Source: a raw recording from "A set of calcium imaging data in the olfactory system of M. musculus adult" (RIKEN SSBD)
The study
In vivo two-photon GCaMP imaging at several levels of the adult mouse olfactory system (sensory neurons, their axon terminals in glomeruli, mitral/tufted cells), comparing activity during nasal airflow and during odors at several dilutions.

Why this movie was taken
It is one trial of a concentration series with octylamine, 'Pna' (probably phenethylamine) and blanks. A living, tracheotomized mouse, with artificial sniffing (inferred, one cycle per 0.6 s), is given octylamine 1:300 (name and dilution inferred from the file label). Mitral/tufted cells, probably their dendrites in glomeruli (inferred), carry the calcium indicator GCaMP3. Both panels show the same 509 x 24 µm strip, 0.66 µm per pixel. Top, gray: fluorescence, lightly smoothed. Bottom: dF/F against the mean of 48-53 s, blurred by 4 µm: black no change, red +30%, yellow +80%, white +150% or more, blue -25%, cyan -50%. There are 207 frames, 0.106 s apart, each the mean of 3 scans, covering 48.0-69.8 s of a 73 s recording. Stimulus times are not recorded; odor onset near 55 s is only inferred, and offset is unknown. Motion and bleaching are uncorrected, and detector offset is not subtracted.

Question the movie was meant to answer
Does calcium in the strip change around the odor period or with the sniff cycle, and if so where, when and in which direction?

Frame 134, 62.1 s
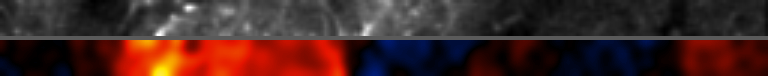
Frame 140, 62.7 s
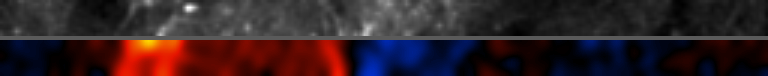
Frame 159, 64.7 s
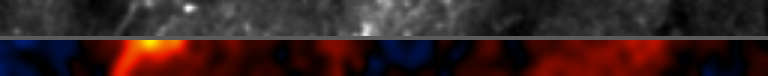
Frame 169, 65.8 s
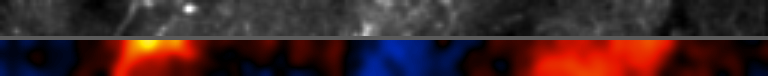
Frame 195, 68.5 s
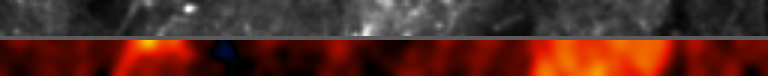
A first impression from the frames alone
Activity passes from the hot patch to immediate neighbors that outlast it by seconds. Frames: the hot patch collapses between 62.1 and 63.6 s, while an arch-shaped set of structures 10-30 µm away stays bright, reaches about 65-70% near 66 s and is still about 40% at the end. The arch includes the slanted process, so it may be a few branches of one cell or the rim of another glomerulus. The notes report that these neighbors fell with the odor in the weaker trial, so persistence seems to depend on concentration. Inference: lingering odor on a high-affinity receptor, release from local inhibition, or regenerative dendritic excitation.

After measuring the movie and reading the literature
Strong odor delays a dendrite's response until afterwards
In one trial in one mouse, a small group of nerve-cell branches that answers weak octylamine at once answered strong octylamine only weakly, then climbed near the odor's end and stayed active for at least seven seconds after its neighbor switched off; the cause is untested.

First the gaps: one octylamine 1:300 trial, one mouse, no odor trace, dilution confounded with order, and no tracing, terminal imaging or drug. What happens is seen; why is not.

The observation is real. Three neighboring structures outside the edge of the responding patch stay active after it collapses. The patch edge falls from 187 to 29% (gray panel) between 61-62 and 63-64.5 s; the spot goes from 170 to 224% and is 175% at the end. Drift is at most 0.33 um. Averaging three scans into 0.106 s frames is too brief to create a seconds-long tail or erase a 0.6 s rhythm that the patch in the same frames keeps. Blur and glow could mix neighbors, so I subtracted adjacent flanks: the spot is 18% at 57-59 s and 164% at 64.6-67 s, the slanted process 3 and 106%. The excerpt ends before the tail does. The absolute gray percentages are uncalibrated.

Activity does not pass from the patch. The arch starts climbing at about 59.5 s, before the patch falls, and in 2 of 2 Pna trials it is active while the patch is near baseline. Its parts share a slow time course (r 0.91-0.97), but fast residuals correlate weakly, so one cell is not proved.

Concentration makes the contrast. At octylamine 1:2700 the flank-subtracted spot reaches 148% at once, is sniff-locked in 2 of 2 windows, and falls with the odor. At 1:300 it is not significantly locked in either odor window. Large persistence occurs in 0 of 3 other odor movies and 0 of 1 blank.

I infer that strong octylamine pushes a sensitive unit beyond its range, by receptor silencing or bulbar inhibition, and that adaptation and washout release it. Several measurements do not fit neatly. Recovery precedes offset. Sniff locking returns in only 1 of 3 later windows, with a phase unlike the weak-odor phase. The slanted process is far brighter in the tail (106%) than at any time at 1:2700 (30%), so the tail is not a replay. Pna 1:300 reduces the response but leaves only a small late creep in the process (25%). A second late region barely responds to weak octylamine.

Nearest opened paper: PMC11908152 reports mitral/tufted glomeruli that respond less at high concentration; OFF cells are also known (PMC3578271). What remains is the timing switch in the same unit. The probable source paper and the key afterimage paper could not be opened, so I call this a new case of a known kind, needing repeats at randomized dilutions with an odor sensor.

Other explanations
Shares are meant as exclusive with the 60% above. Pure lingering odor with monotonic drive, 12%: explains the tail, not the weak early response. Regenerative/persistent dendritic excitation, 10%: no tail follows the larger early responses to octylamine 1:2700 and Pna 1:8100 (0 of 2); late sniff locking argues for nasal input but only in 1 of 3 windows. One-off state change, mistimed valve or residue, 9%: cannot be excluded with one trial; patch and far-right glomerulus switch off normally at 61.8-62.5 s. Motion, focus, glow or display artefact, 4%: drift at most 0.33 um and flank subtraction strengthens the effect; slow z-shift not directly testable. Dedicated OFF-type juxtaglomerular cell, 3%: the same unit is ON in 3 of 3 other odor trials. Activity handed over from the patch, 2%: contradicted by order in this trial and by 2 of 2 Pna trials.

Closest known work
Nearest opened: PMC11908152, mitral/tufted glomeruli in awake mice; nearly half respond less beyond some concentration, more so in sensitive ones, attributed to inhibition. Same: weaker response at high dose in a unit sensitive to low dose. Differs: different odors, response scored in the odor window; no late recovery or tail in the passages read. Left as new: the timing, i.e. the same unit going from prompt and locked to delayed and outlasting the odor. Others opened: PMC3578271, juxtaglomerular OFF cells, 3% of responders, and 2% of glomerular regions; differs, transient at offset and no same-cell ON at lower dose in passages read. PMC8059884, slow and prolonged glutamate input to mitral/tufted dendrites; no dose switch in passages read. PMC4219419, slow, persistent and occasional off responses in mitral cells. PMC7198493, receptor neurons lacking OMP silenced by depolarization; mechanism lead only. PMC5890244, sister cells differ in time course and dose. PMC8127944, plume tracking, not this. PMC9352350, dorsal amine-sensitive glomeruli. Not opened: Patterson 2013 odor afterimage (PMC3761593, not in collection), Matsumoto 2009 persistent mitral discharge (seen as citations), and depolarization block in fly larvae (from memory, not found); these could reduce the novelty.

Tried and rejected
Handoff from the patch: rejected by timing and by 2 of 2 Pna trials. Membership in the left glomerulus: not supported, since that ends this trial near baseline (slow r -0.80 to -0.83), though both respond to Pna. Glow from the patch: real, about half of the early 1:300 signal at the spot and most at the process, removed in a check. Between-movie shifts up to 4.2 px were corrected. Free-frequency sniff fits gave weak tail locking; fixed-frequency fits were used next. Chance level: 2 of 8 blank or octylamine pre-odor spot/process checks in the 49-51.4 s window and similar tests reached p 0.04, so only p<0.01 is relied on. Spatial correlation of late map with Pna maps (0.93-0.95) is mostly shared anatomy: blank gives 0.3-0.4, octylamine 1:2700 0.76. Fast residuals among arch parts correlate only 0.22-0.44, so one cell is not shown. The static bright point (x 183-195) stays up 16-19% in this trial, from adjacency or a slight shift; it is not the active spot. The thin arc on the other side of the patch has late half-off (63.1-64.6 s) in 4 of 4 odor trials, so a lag of 1-3 s is ordinary there.

